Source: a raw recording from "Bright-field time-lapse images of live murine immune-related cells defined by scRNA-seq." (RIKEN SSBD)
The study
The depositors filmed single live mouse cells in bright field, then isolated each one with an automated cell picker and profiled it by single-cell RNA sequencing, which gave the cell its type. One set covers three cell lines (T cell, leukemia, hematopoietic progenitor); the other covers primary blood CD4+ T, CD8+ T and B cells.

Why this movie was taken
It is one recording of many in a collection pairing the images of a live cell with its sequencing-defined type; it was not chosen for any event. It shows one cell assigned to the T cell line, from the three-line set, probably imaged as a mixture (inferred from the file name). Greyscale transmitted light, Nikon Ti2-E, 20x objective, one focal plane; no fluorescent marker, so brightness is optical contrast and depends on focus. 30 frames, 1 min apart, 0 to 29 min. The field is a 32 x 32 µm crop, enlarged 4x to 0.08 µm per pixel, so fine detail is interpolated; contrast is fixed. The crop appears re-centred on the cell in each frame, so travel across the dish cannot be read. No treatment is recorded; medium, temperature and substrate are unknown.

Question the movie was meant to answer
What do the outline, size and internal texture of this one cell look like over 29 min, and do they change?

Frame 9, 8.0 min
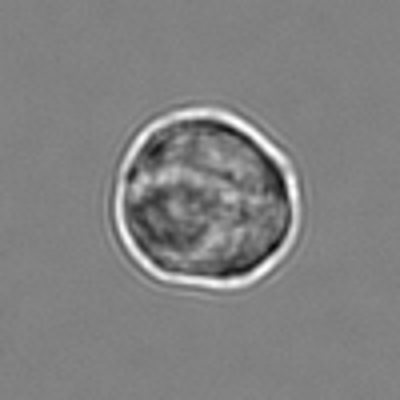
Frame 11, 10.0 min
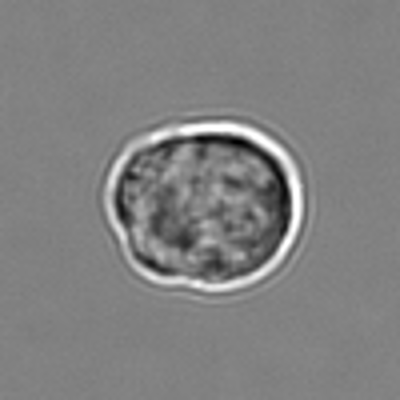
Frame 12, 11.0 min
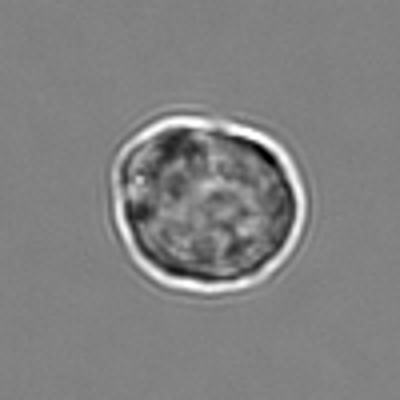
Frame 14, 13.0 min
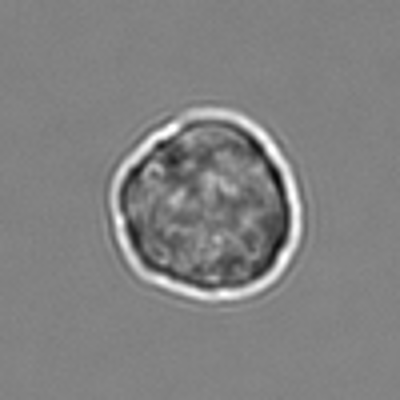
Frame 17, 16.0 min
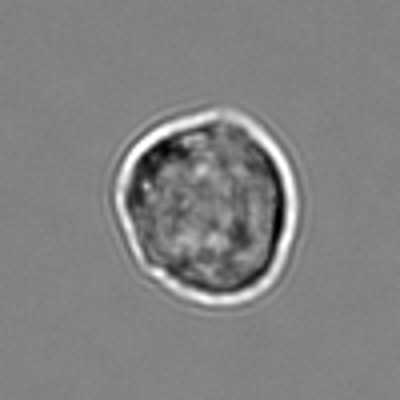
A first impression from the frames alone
An optically distinct pole may persist for about 20 min in a cell whose outline shows no lasting polarity. Seen: dark patches, bright granules or both recur under roughly the same side from 8-9 min onward. There is a bright granule at 9 and 11 min, dark patches at 11-12, two granules at 15, dark material plus a granule at 16, a cluster at 18, paired dark patches at 22-24, a dense rim at 25, and a broad patch at 27 that shifts round at 28. Continuity is strong only at 15-16 and 22-25 min; at other times the structures change form or fade. Established: in lymphocytes, the centrosome, Golgi, vesicles and many mitochondria often gather on one side of a large nucleus. Inference: this could be a concealed internal axis that outlives the 1-3 min surface deformations. The notes treat the episodes mostly one at a time, and the summary claims continuity only from 22 min. Different objects passing through focus, or shading fixed in the camera frame, could mimic one pole.

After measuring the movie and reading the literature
A round T cell may keep a grainier side
In one unlabelled movie of a round T cell, grainy and dark patches gather on one side for roughly 15 to 20 minutes, but weakly enough that a few separate short episodes could explain it; two of the three other T cells opened show a much steadier grainy side, probably ordinary crowding of organelles beside the nucleus.

A rounded T cell is mostly nucleus, with cytoplasm squeezed into a shell that is often thicker on one side. The first reader suspected that this cell keeps such a side for about 20 min. The bias is there, but its continuity is not secured.

What speaks against comes first. Over the whole movie the direction of fine texture is only marginally consistent (R 0.31, p = 0.051). The best window, chosen without the reader's hint, is frames 12-26. It stands out if frames are independent (p = 0.0003), but not clearly if structures last 4-6 min and then reappear at random (p = 0.054-0.113). Mean darkness and most inner bands show nothing significant, and no granule could be followed. In the outer band, brightness already favours the left in frames 1-8, so part of the left-right contrast may be optical.

What speaks for: in frames 9-30 the left quadrant is the more textured in 19 of 22 frames, with the median ratio rising from 0.66 to 1.82. The direction is 171-176 degrees with R 0.45-0.69 depending on filter scale, and it drifts at about 4.5 degrees a minute. It survives native-pixel binning, removal of ring brightness and division by the early pattern, so enlargement or simple shading did not create it.

The outline claim needs correcting. The long axis has 3-4 min of memory and the ring is steadily brighter at upper right. The pole's memory fades by 8 min over all frames, only a few minutes longer than shape and in a different harmonic, so 'outlives the outline' is weak in this cell.

Of three other T-line cells, two have strong texture poles through all 30 frames (R 0.92 and 0.79); the third is as equivocal as this one. A progenitor and a leukemia cell show none, but neither is a well-matched comparison. In one poled cell, a granule-filled crescent beside a smooth round area, probably the nucleus, is visible directly. A lasting grainy side is therefore clear in 2 of 4 T-line cells, and this movie is not one of them.

Inference: organelles beside an off-centre nucleus is the likeliest account (about 50%), with separate episodes next (about 30%). No label or focal stack tests either, and a polarity axis is untested. The nearest opened paper (PMC12457651) shows with labels that the centrosome biases where a rounded T cell later polarises. The record has no paper and says nothing about this. Labelled centrosome, nucleus and lysosomes with focal stacks would decide.

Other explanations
1. A few unrelated episodes of 4-6 min that happened to share a side: about 30%. For: block-scan p 0.054-0.113, changing forms, no granule followed. Against: fixed-window block p = 0.030-0.044 at 4-5 min, orderly drift.
2. Fixed optical asymmetry (oblique light, tilt) biasing the left side: about 12%. For: ring brightest near 41-57 deg throughout; outer bright excess left and darkness right already in frames 1-8. Against: fine texture in frames 1-8 is not left; it survives removal of ring brightness and of the frame 1-8 pattern; poles in plate12_61 and plate13_74 point to about 93 and -119 deg, though those are other plates, not the same field.
3. Outline leakage or centring error: about 4%. Texture versus local radius or curvature -0.08 to 0.00 in this cell; centring jitter weakens but does not abolish it (R 0.38-0.63).
4. A pole present throughout but out of focus before frame 9, brought round by cell turning: about 4%; untestable in one plane.
Pole and long axis are not coupled beyond time-shifted data (0.30 against 0.12-0.54).

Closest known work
PMC12457651 (opened), nearest: in rounded CEM T cells with GFP-centrin1, the chemokine-induced front opens preferentially near the centrosome (mean 59.7 deg, median 37.5 deg, 60 cells). Same: an internal side exists before the outline polarises. Differs: human, labelled, stimulated; no persistence at rest in the passages read.
PMC4802043 (opened at passages): in resting lymphocytes, mainly B cells, centrosomal actin ties the centrosome to the nucleus. A possible basis for a stable side; no label-free time course in the passages read.
PMC2808253 (opened at passages): uropod proteins still cluster in nocodazole-treated CEM cells without a stable uropod, but in most resting control cells ICAM-3 and phospho-ERM are not polarised, which speaks against assuming a surface axis at rest.
PMC6922317 (abstract only): label-free contrast from lipid droplets and mitochondria; not T cells.
Left as new: only a label-free, minute-scale description of a grainy side, clear in 2 of 4 T-line cells and equivocal in this one.

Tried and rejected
Mean darkness at 0.45-0.80 radius: no pole. Inner bands: weak or absent. Whole-movie test: p = 0.051; block-scan tests equivocal. Puncta detection: no track in this cell, while the same plot shows a persistent dark spot near 40 deg in plate12_61, so it finds a clear case. Coupling to the long axis: none. Processing: the 4x enlargement does not create the bias (native 100 px R 0.56); no averaging was done; re-centring removes travel but cannot rotate the cell, and centring error of 4 px lowers R to 0.38-0.63; single-plane cropping can hide or reveal structures and remains a live cause of the gaps. Withdrawn from my first draft: that outline leakage was excluded outright, that background differences were all under 1 grey level (one movie reaches 1.42), and that about 20 min was supported.

